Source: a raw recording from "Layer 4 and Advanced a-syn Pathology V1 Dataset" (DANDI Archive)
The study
Alpha-synuclein preformed fibrils, which seed Lewy-like aggregates, were injected into mouse primary visual cortex (V1). Neuronal calcium was then imaged in vivo to follow activity in layer 4 (3-6 months after injection) and, in another mouse line, at an advanced stage of pathology.

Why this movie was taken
It is one of many recordings, not chosen for its content, and may be uneventful. It shows V1 of live Scnn1a-Cre:GCaMP8s mouse 1238, 4 months after injection; the file does not say whether it received fibrils or was a control. Two-photon imaging of GCaMP8s, targeted mainly to layer 4 excitatory neurons; it brightens when they fire and does not label aggregates. The run is labelled DG, read as drifting gratings; stimulus times are not stored. Left: fluorescence, fixed contrast. Right: same field, dF/F above each pixel's 30th percentile in the clip, black 0% to white +78%; fine speckle is noise and embossed edges are tissue motion. Excerpt of raw frames 425-1024 of 1500, imaged at 10 Hz, 4 averaged per frame: 150 frames, 0.4 s apart, 0-59.6 s. Frames rigidly aligned (largest shift 7 px) and smoothed; bleaching not corrected. Scale not recorded; the picture may be rotated or mirrored.

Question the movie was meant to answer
Which labelled neurons, if any, change in calcium signal during a visual stimulation run, and when and where in the field?

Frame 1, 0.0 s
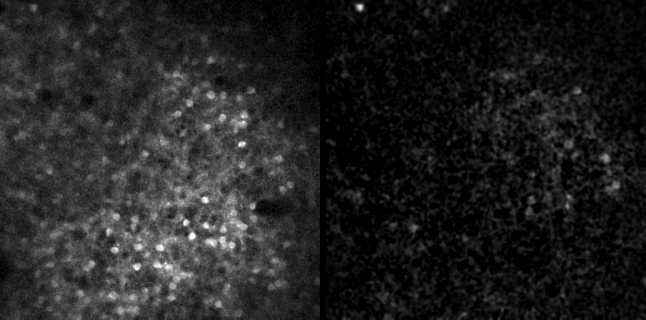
The system is a patch of mouse primary visual cortex, where layer 4 excitatory neurons receive visual input from the thalamus and pass it to other cortical layers, while local inhibition helps shape their responses. When these cells fire, calcium enters through voltage-gated channels and GCaMP8s brightens, then dims over a fraction of a second or more as calcium is cleared, so each 0.4 s frame reports recent spiking rather than single spikes. Many V1 neurons prefer particular grating directions, so drifting gratings should recruit different subsets in turn. The study asks whether fibril-seeded alpha-synuclein pathology alters this activity, but this mouse's treatment is unknown and aggregates are not labelled.

Compact somata crowd one part of the field amid hazy neuropil, with darker round gaps that are probably unlabelled cells or nuclei; a larger dark oval beside them is probably a blood vessel. The population is now mostly quiet. One soma far from the dense cluster is clearly above its baseline, and a few near the presumed vessel are modestly raised. Many of the brightest somata show little dF/F, so their brightness probably reflects expression or resting calcium. Whether a grating is on cannot be told.

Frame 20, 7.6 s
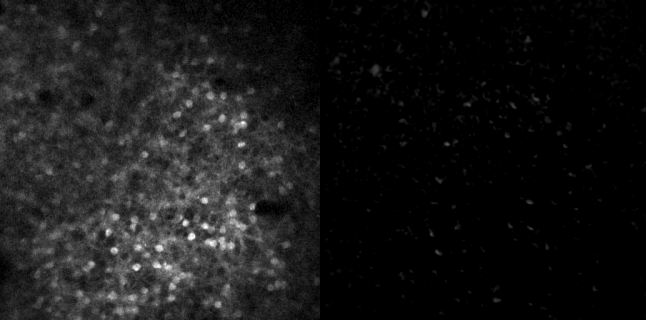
Neurons fired a few at a time, while diffuse signal rose and fell several times, so strong firing here is sparse and staggered rather than population-wide. The somata raised at the start near the presumed vessel faded by 2.4 s, as expected when calcium is cleared after spiking stops. The isolated soma far from the cluster faded slowly, rose again at 4.0 s, was still at about half its starting level at 5.2 s and neared baseline only after 6.8 s. That is too long for one GCaMP8s transient, so it probably fired repeatedly.

At 0.8 s a different soma rose alone in the arm of the cluster farther from the vessel. At 4.0 s a few other somata in that arm brightened together and were mostly back to baseline by 5.2 s. Shared thalamic drive from a grating could explain this, but so could spontaneous or arousal-linked firing.

The largest haze rise came at 6.0 s, across nearly the whole field, yet it brought few strong somata: one cluster soma had risen briefly at 5.6 s and another stayed modestly raised to 6.8 s. Neuropil activity or axial motion could lift the haze. By 7.6 s the field is nearly silent; most remaining thin crescents are tissue motion.

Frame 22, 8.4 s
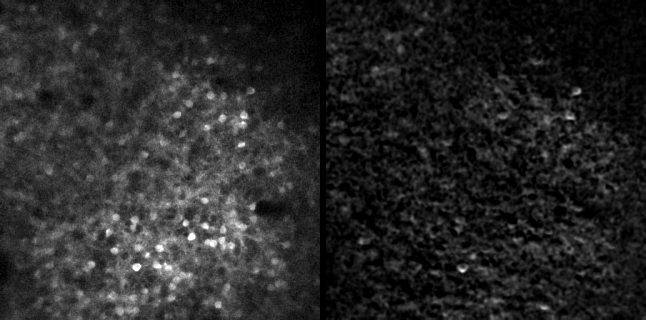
Activity returned abruptly. The field was still nearly silent at 8.0 s, but by 8.4 s the neuropil between cells had risen modestly almost everywhere and a few somata stood out above it. Two of these lie at the edge of the arm farther from the presumed vessel, and one already bright soma in the dense cluster brightened further, so high resting fluorescence does not mean a cell is unresponsive.

The haze pools calcium from many labelled dendrites and axons, so a real rise would suggest broad, weak input that drives only a few cells to fire strongly. In layer 2/3 of mouse V1, neuropil follows gratings more reliably than nearby somata do (PMC5519560), so a grating onset could do this, as could a change in arousal. The rise at 4.0 s also paired haze with a few somata, whereas the larger one at 6.0 s recruited hardly any, so the two are only loosely coupled. The streaked, embossed texture shows that the tissue also moved, so part of the diffuse rise, and of the crescent-shaped soma signals, may be motion. Whether these somata stay raised and then decay will help separate firing from movement.

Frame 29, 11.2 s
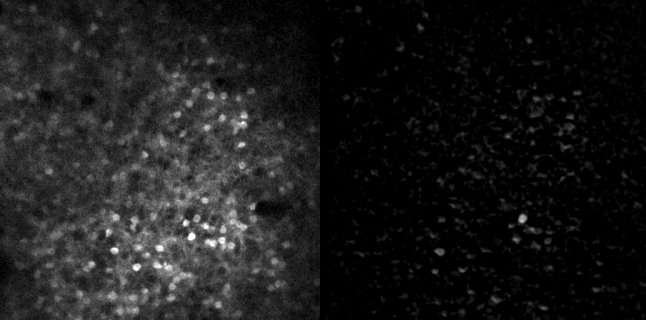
The neurons recruited at 8.4 s were truly firing: they stayed raised as filled, round somata for over a second and then decayed, which motion alone would not produce. In the arm farther from the vessel, several somata brightened together through 8.8 and 9.2 s, and two at its edge were strongest at 9.6 s. The bright dense-cluster soma stayed raised over the same period, and all had largely subsided by 10.4 s. One soma between arm and cluster rose only at 9.2 s and was nearly gone by 9.6 s, suggesting a brief burst, whereas the edge cells probably kept spiking.

A different neuron took over as they faded. At 10.8 s a previously dim soma in the dense cluster, toward the vessel, brightened sharply while its neighbours barely changed; by 11.2 s its calcium was already falling. The haze peaked near 9.2 s and is now mostly gone. This hand-off could reflect different grating preferences or response phases, but spontaneous firing remains possible.

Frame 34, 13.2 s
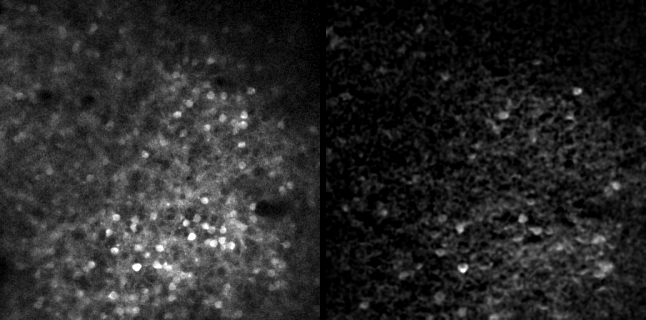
A third episode of activity is starting, after the soma that fired at 10.8 s cleared its calcium and the field fell nearly silent by 12.0 s. One bright soma in the dense cluster, on the side away from the vessel, led: it rose at 12.4 s and was strongest at 13.2 s, probably through continued spiking, although its cup-shaped signal includes some motion. The 10.8 s soma also rose again weakly from 12.4 s, and a patch at the cluster's edge below the vessel brightened from 12.8 s.

By 13.2 s recruitment has spread: two somata in the farther arm and others on the outer flank near the vessel stand out, while neuropil haze rises through the cluster and arm. Haze has accompanied somatic firing near 4.0, 8.4 and 13.2 s, four to five seconds apart, but it also rose at 6.0 and 10.8 s, so these three do not by themselves make a stimulus rhythm. Repeated gratings could produce such bouts, and spontaneous or arousal-linked activity with accompanying motion could look similar.

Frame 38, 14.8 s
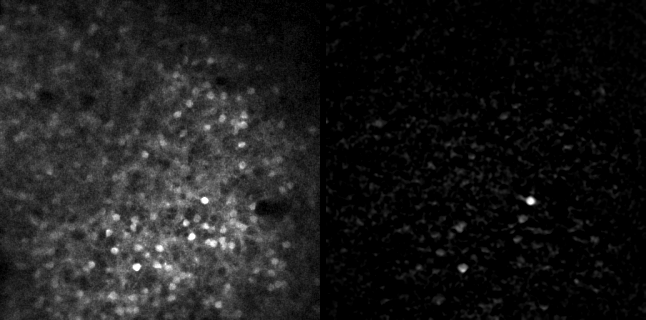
The third episode narrowed from broad, weak recruitment to strong firing in one neuron. The farther-arm somata and outer-flank patches raised at 13.2 s were weaker by 13.6 s and largely gone by 14.0 s. As they faded, a soma on the vessel-facing side of the dense cluster began to rise at 14.0 s, reached the top of the dF/F range at 14.4 s and remained strong at 14.8 s. This steep rise probably reflects a burst of spikes. A short, tapering extension from the soma is probably a proximal dendrite, also filled with calcium.

The bright soma that led the episode stayed raised throughout and looks more filled at 14.0 s, supporting sustained firing rather than motion alone; it is now dimming. Weak haze lingered until 14.4 s, then nearly vanished within one frame, perhaps partly because the tissue settled back into plane. Late recruitment again follows the broader rise, as at 10.8 s, which could reflect differing response phases, grating preferences or chance.

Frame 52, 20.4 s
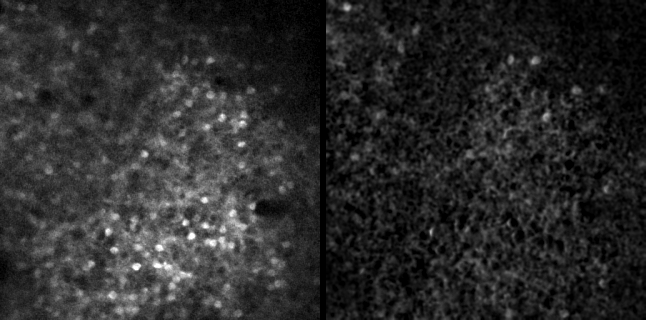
The vessel-facing neuron that burst at 14.4 s fired a second strong burst, about four seconds after the first. Its calcium had fallen to a modest level by 16.8 and 17.6 s, then climbed through 18.0 s to a new peak at 18.4 s, when the tapering presumed dendrite was visible again. It was weak by 19.6 s and lost in the haze by 20.4 s. The bright soma that led the third episode faded more gradually.

Before this second burst, firing spread again. Somata at the arm's outer edge rose at 16.8 s, and by 17.6 s cells on the flank just beyond the vessel stood out as the neuropil brightened. The neuron was already rising within about half a second of this haze, sooner than after the 13.2 s rise, so its delay is not fixed. A response to a repeated grating could still explain the four-second interval, although two repeats could be chance.

At 20.4 s haze is building again, about three seconds after the last rise, with several filled somata at the arm's far end and one distant cell. Embossed edges in the dense cluster show that motion contributes.

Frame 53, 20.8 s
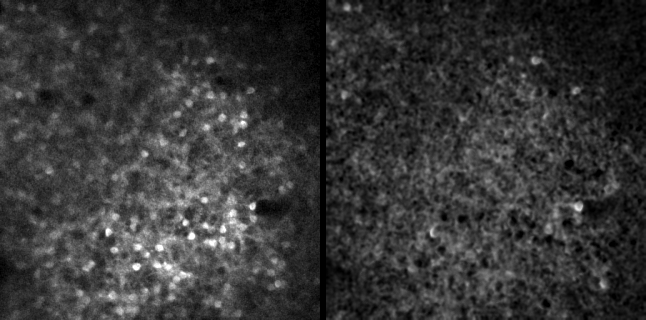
Diffuse calcium signal now dominates over firing in individual cells. Within 0.4 s the neuropil rose across nearly the whole field, while the arm's far-end somata split: two stayed raised, though one weakened, and the others largely faded. Broad synaptic input or arousal could lift the haze this way. However, several somata in the dense cluster stand out as dark holes at or below their own baseline. Because haze should also leak into those cells, their darkness suggests the tissue shifted, probably partly in depth, so the haze cannot be read as activity alone.

The clearest new candidate for firing is a soma abutting the presumed vessel, which brightened from near baseline and looks filled and round. A burst of spikes is likely, although movement against the dark vessel could add to its signal. In contrast, the bright soma on the cluster's opposite side gained only a crescent along one edge, as expected from displacement. Whether the vessel-side soma decays smoothly will help decide.

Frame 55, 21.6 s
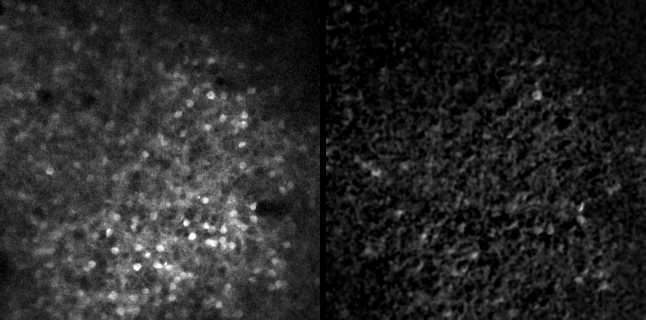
The broad calcium rise collapsed within 0.8 s, leaving scattered candidates for firing. The haze weakened at 21.2 s and was mostly gone by 21.6 s, so its source was brief: either a short bout of synaptic input and arousal whose calcium then cleared, or tissue returning toward its usual depth. The dark somata persisted at 21.2 s and then merged into the falling background, so displacement outlasted the haze peak.

The soma abutting the vessel dimmed at 21.2 s and was reduced to thin edge fragments by 21.6 s. Its decline fits a short burst, but that ending makes movement against the vessel a stronger alternative than before.

The arm's two raised somata also faded, while a different arm soma rose at 21.6 s. Its filled, round signal and brighter raw fluorescence favour firing. A soma far from the cluster also brightened, less distinctly. This again resembles late recruitment after a haze rise, though embossed edges remain widespread.

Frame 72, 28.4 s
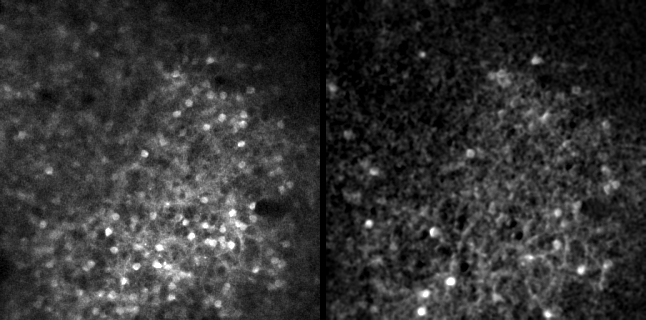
The layer 4 population has moved from near silence to its broadest firing so far. The arm soma that rose at 21.6 s was truly active: it was strongest at 23.2 to 23.6 s while the field went quiet, then dimmed by 24.8 s, too long for one brief burst. A flank cell away from the vessel rose at 24.4 s, nearly faded by 26.8 s and has risen again, so it fired at least twice.

Diffuse haze peaked at 25.6 s with a few cluster somata and waned by 26.8 s. Then, at 27.2 s, three neighbouring somata at the cluster's end opposite the arm lit up strongly within one 0.4 s frame, one with a probable dendrite. All three remain bright at 28.4 s as haze rebuilds, joined by a soma on the cluster's side away from the vessel, others beyond the vessel, and scattered distant cells. The abrupt, joint onset suggests shared drive to these three. The larger haze rises at 13.2, 17.6, 20.8 and 25.6 s lie three to five seconds apart with smaller ones between, so a stimulus rhythm is neither shown nor excluded; arousal could also recruit cells this widely.

Some normally bright somata are now dark holes, suggesting a depth shift that may exaggerate weaker rises and the newly visible neurites.

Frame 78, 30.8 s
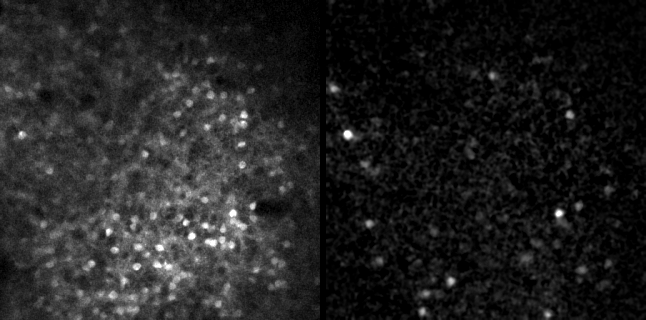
The broad bout peaked near 29.6 s and then narrowed to a few strongly firing neurons, with different cells taking over as it waned. The three neighbouring somata at the cluster's end faded gradually and are still modestly raised, so their signal was mainly firing and not just a depth shift. A cluster soma close to the vessel climbed through this interval, was strongest from 29.6 to 30.4 s and remains bright, which suggests sustained spiking. It lies nearer the vessel than the neuron that burst at 14.4 and 18.4 s, which stayed near baseline here. An arm-edge soma jumped at 29.6 s, as the haze rose again, then dimmed steadily, as calcium does after one burst. A distant soma rose at 30.0 s and is now among the strongest.

The haze and the dark holes vanished together by 30.8 s, so some of the haze was probably tissue displacement; loss of shared input or arousal could explain the rest. The soma abutting the vessel brightened across its whole body at 29.2 and 29.6 s, about twice as much as the neuropil beside it and with a probable dendrite lit, then dimmed with a partial rebound at 30.4 s. Sideways motion alone would not do this, so it probably fired, although a depth shift could add.

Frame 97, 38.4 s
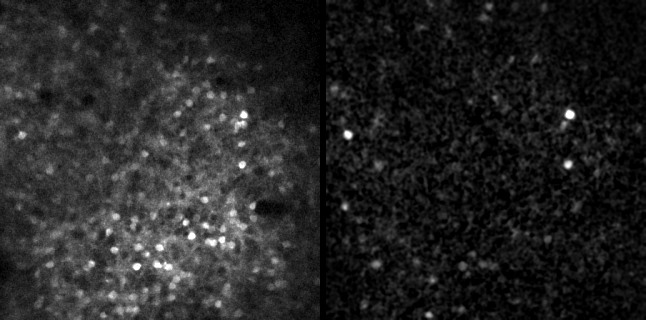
Firing has concentrated in a few neurons, two of them at the arm's outer edge and active on different schedules. The field was almost silent by 32.0 s, as the cluster soma close to the vessel cleared much of its calcium. By 33.2 s the haze had returned and one arm-edge soma, the one that jumped at 29.6 s, fired strongly. It dimmed by 34.8 s, then climbed to the top of the dF/F range at 36.4 s, with haze again, and stays bright. Its nearby partner rose steeply only from 34.4 s, after the haze fell, peaked at 35.2 to 35.6 s and is still raised, so it probably kept spiking. Different grating preferences or response delays could separate them.

The distant soma faded at 32.0 s, refired at once, faded again by 36.4 s and is strong now, so it has fired repeatedly. The larger haze rises at 29.6, 33.2 and 36.8 s are just under four seconds apart, as repeated gratings could produce, though arousal remains possible. The soma abutting the vessel showed only a crescent at 32.8 and 33.2 s, which is motion, but looked filled at 36.8 s, so it probably also fires at times.

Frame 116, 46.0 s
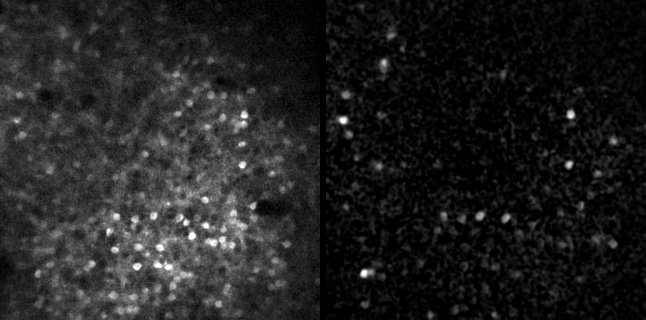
Layer 4 firing has shifted from the two arm-edge neurons to a wider, staggered set, renewed with each diffuse rise. Haze returned through the dense cluster at 40.8 s, when one cluster soma brightened. That soma had faded by 42.4 s, flared again by 43.6 s and once more at 45.2 s, so it fired at least three bursts. A neighbour in the cluster flared at 43.2 s and peaked with it at 45.2 s; both are now dimming together, as calcium does once spiking slows. Cells on the flank beyond the vessel rose at 43.2 to 44.4 s. An outlying soma at the cluster's end opposite the arm rose at 40.8 s, weakened and rose strongly from 43.2 s.

The upper arm-edge neuron has stayed raised since 36.4 s, too long for one transient, so it probably kept spiking or refired. Its partner weakened by 40.4 s and recovered with the haze. Among the distant cells, the earlier strong soma faded while a close neighbour took over.

Haze rose at 40.8, 43.2 and 45.2 s. The first and last keep roughly the earlier four-second spacing, but the one between does not, so a stimulus rhythm remains unproven.

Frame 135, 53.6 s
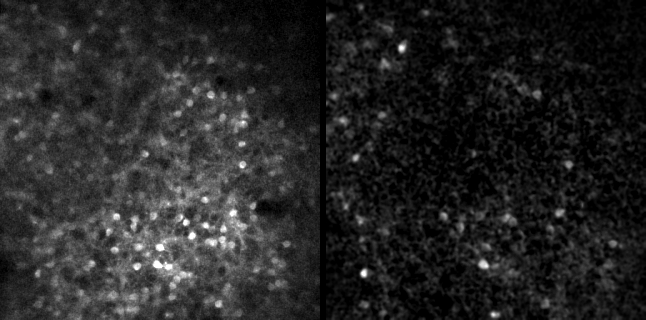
Layer 4 activity fell nearly silent and then resumed in different cells. The upper arm-edge neuron finally cleared most of its calcium by 47.2 s, just after its partner had become the strongest cell in the area at 46.8 s, so these neighbours do not simply share one drive. By 48.4 s most cells and the haze were quiet, but the outlying soma at the cluster's end opposite the arm remained raised, as it has, with fluctuations, through 53.6 s. It probably keeps spiking or refires.

A flank cell beyond the vessel stood out at 49.6 s. One of the two cluster cells dimming at 46.0 s flared again from 52.0 s with a probable dendrite lit, and was already fading by 53.6 s, consistent with a short burst. Now haze has returned with a filled, strongly firing soma deeper in the cluster, while a distant cell raised since about 49.2 s is strong. The field's haze rose at 49.2 s, more at 50.8 s and again now, so the recent rises do not keep one fixed spacing.

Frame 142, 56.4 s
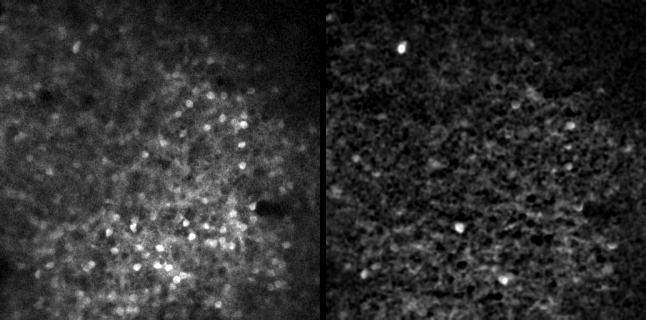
Layer 4 firing passed from one set of cluster neurons to another, and this time one cell led the diffuse rise. The deeper cluster soma stayed strong at 54.0 s, then cleared its calcium and was gone by 55.2 s, as after a short burst. By then a different cluster soma had brightened while the field was quiet. It stays filled through 56.4 s, so it probably keeps spiking, and its start did not need the broad input suggested by haze. A second cluster soma joined at 56.0 s as haze spread, and an arm soma stands out by 56.4 s.

The outlying soma opposite the arm dimmed until 54.8 s, rose again from 55.2 s to a peak at 56.0 s and is now dimming, which supports refiring. The distant cell did the same on a larger scale: it weakened by 54.8 s, then rose to its strongest so far at 56.0 s.

Dark holes among normally bright somata, and a thin crescent on the vessel's edge, show that displacement contributes to the haze, now under three seconds after the last rise.

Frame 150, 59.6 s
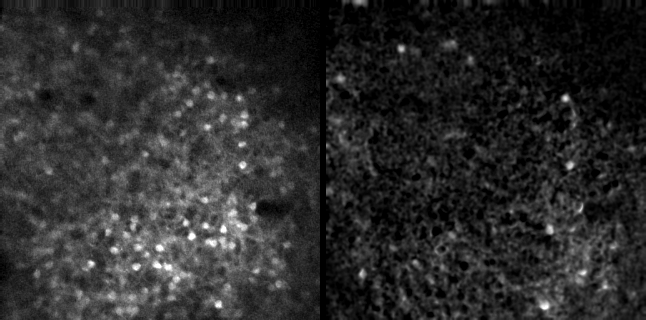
Layer 4 firing passed from the cluster to the arm's outer edge, ending the clip with the same sparse, staggered pattern. The two cluster somata strong at 56.4 s were dimming by 57.6 s and were lost in the haze at 58.0 s, and the distant cell dimmed more slowly. As haze spread at 58.0 s, two arm-edge somata rose together, the second nearer the arm's tip, and both were strong at 58.4 s. The first dimmed from 58.8 s and the tip cell only after 59.2 s; both stayed filled as the haze fell, which favours bursts over motion and fits shared drive at onset.

A soma on the cluster's side away from the vessel flared at 58.8 s, one near the vessel rose at 59.2 s, and a deeper one became distinct at 59.6 s, again recruited late. The soma abutting the vessel shows only a crescent here, so its present signal is mostly displacement.

Across the minute, individual neurons clearly fired and several refired. Beneath the extra rises, the pooled fluorescence carries a 4.0 s cycle that holds its timing throughout and is not matched by sideways tissue motion. Repeated gratings would explain this, but stimulus times are missing, and nothing here reveals whether fibrils altered the activity.

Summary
In mouse V1, layer 4 excitatory neurons receive thalamic visual input and relay it to other layers, while local inhibition helps shape their responses. GCaMP8s reports their recent spiking as calcium enters and is then cleared. Here the population fired sparsely, in staggered groups separated by near silence (7.6, 12.0, 32.0 and 48.4 s). Small groups fired together at 4.0 s and 8.8-9.6 s. A vessel-facing cluster neuron fired strongly at 14.4 and 18.4 s; a different one, closer to the vessel, fired at 29.6-30.8 s. The broadest recruitment came at 27.2-30.0 s, opening with three neighbours that lit up together, then narrowed to a few cells. Two arm-edge neurons dominated by 38.4 s on different schedules, and the upper one stayed raised from 36.4 to about 46 s. Later, firing passed among cluster, distant and arm cells, and one arm-edge pair rose together at 58.0 s. Diffuse neuropil signal rose before or during many of these episodes, but displacement contributed, most clearly at 20.4-21.2, 27.2-29.6 and 56.4-59.6 s.

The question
The movie answers this partly. It shows clearly which neurons changed: the vessel-facing cluster neuron (14.4, 18.4 s), the cluster neuron closer to the vessel (29.6-30.8 s), arm-edge neurons (32.8-47.2 and 58.0-59.6 s), three neighbours at the cluster's end opposite the arm (27.2-30.4 s) and several distant cells. The frame at 38.8 s is especially clean: filled, round somata stand out with little haze. The soma abutting the vessel is mixed: its crescents (21.6, 33.2, 59.6 s) are displacement, but it brightened as a whole at 29.2-29.6 s, about twice as much as the neuropil beside it. The pooled fluorescence follows a 4.0 s cycle with stable timing, which suggests repeated gratings, but without stimulus times the movie cannot show that gratings caused any response. Treatment is unknown, so no pathology effect can be inferred.

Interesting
1. Nearby arm-edge neurons reached their maxima at different times (35.2-35.6 s, and from 36.4 s), and one strengthened as the other cleared at 46.8-47.2 s. They may prefer different directions: tuning in mouse V1 is largely intermixed, with only weak clustering (PMC4974656). The timing difference is clear; its cause is a guess. Stimulus-aligned tuning curves would test it.

2. The 4.0 s cycle kept its timing in each third of the minute, although extra haze rises fell between. It also appears in two of three other grating runs, one from this mouse and one from another, and not in two spontaneous runs, so a stimulus cycle is the likeliest source. The rise scales with local brightness, which argues against stray screen light. About a dozen of 182 somata kept the cycle after the shared signal was removed. Arousal or depth shifts tied to the stimulus remain possible. Stimulus times, running and pupil records, and a calcium-insensitive reference label would separate these.

3. A few neurons stayed raised for many seconds, notably the upper arm-edge cell (36.4-46.0 s). Prolonged signal could mean repeated bursts, stimulus preference or altered excitability. Persistence is clear; its meaning is not. Faster imaging or cell-attached recording, compared between fibril and control mice, would test it.

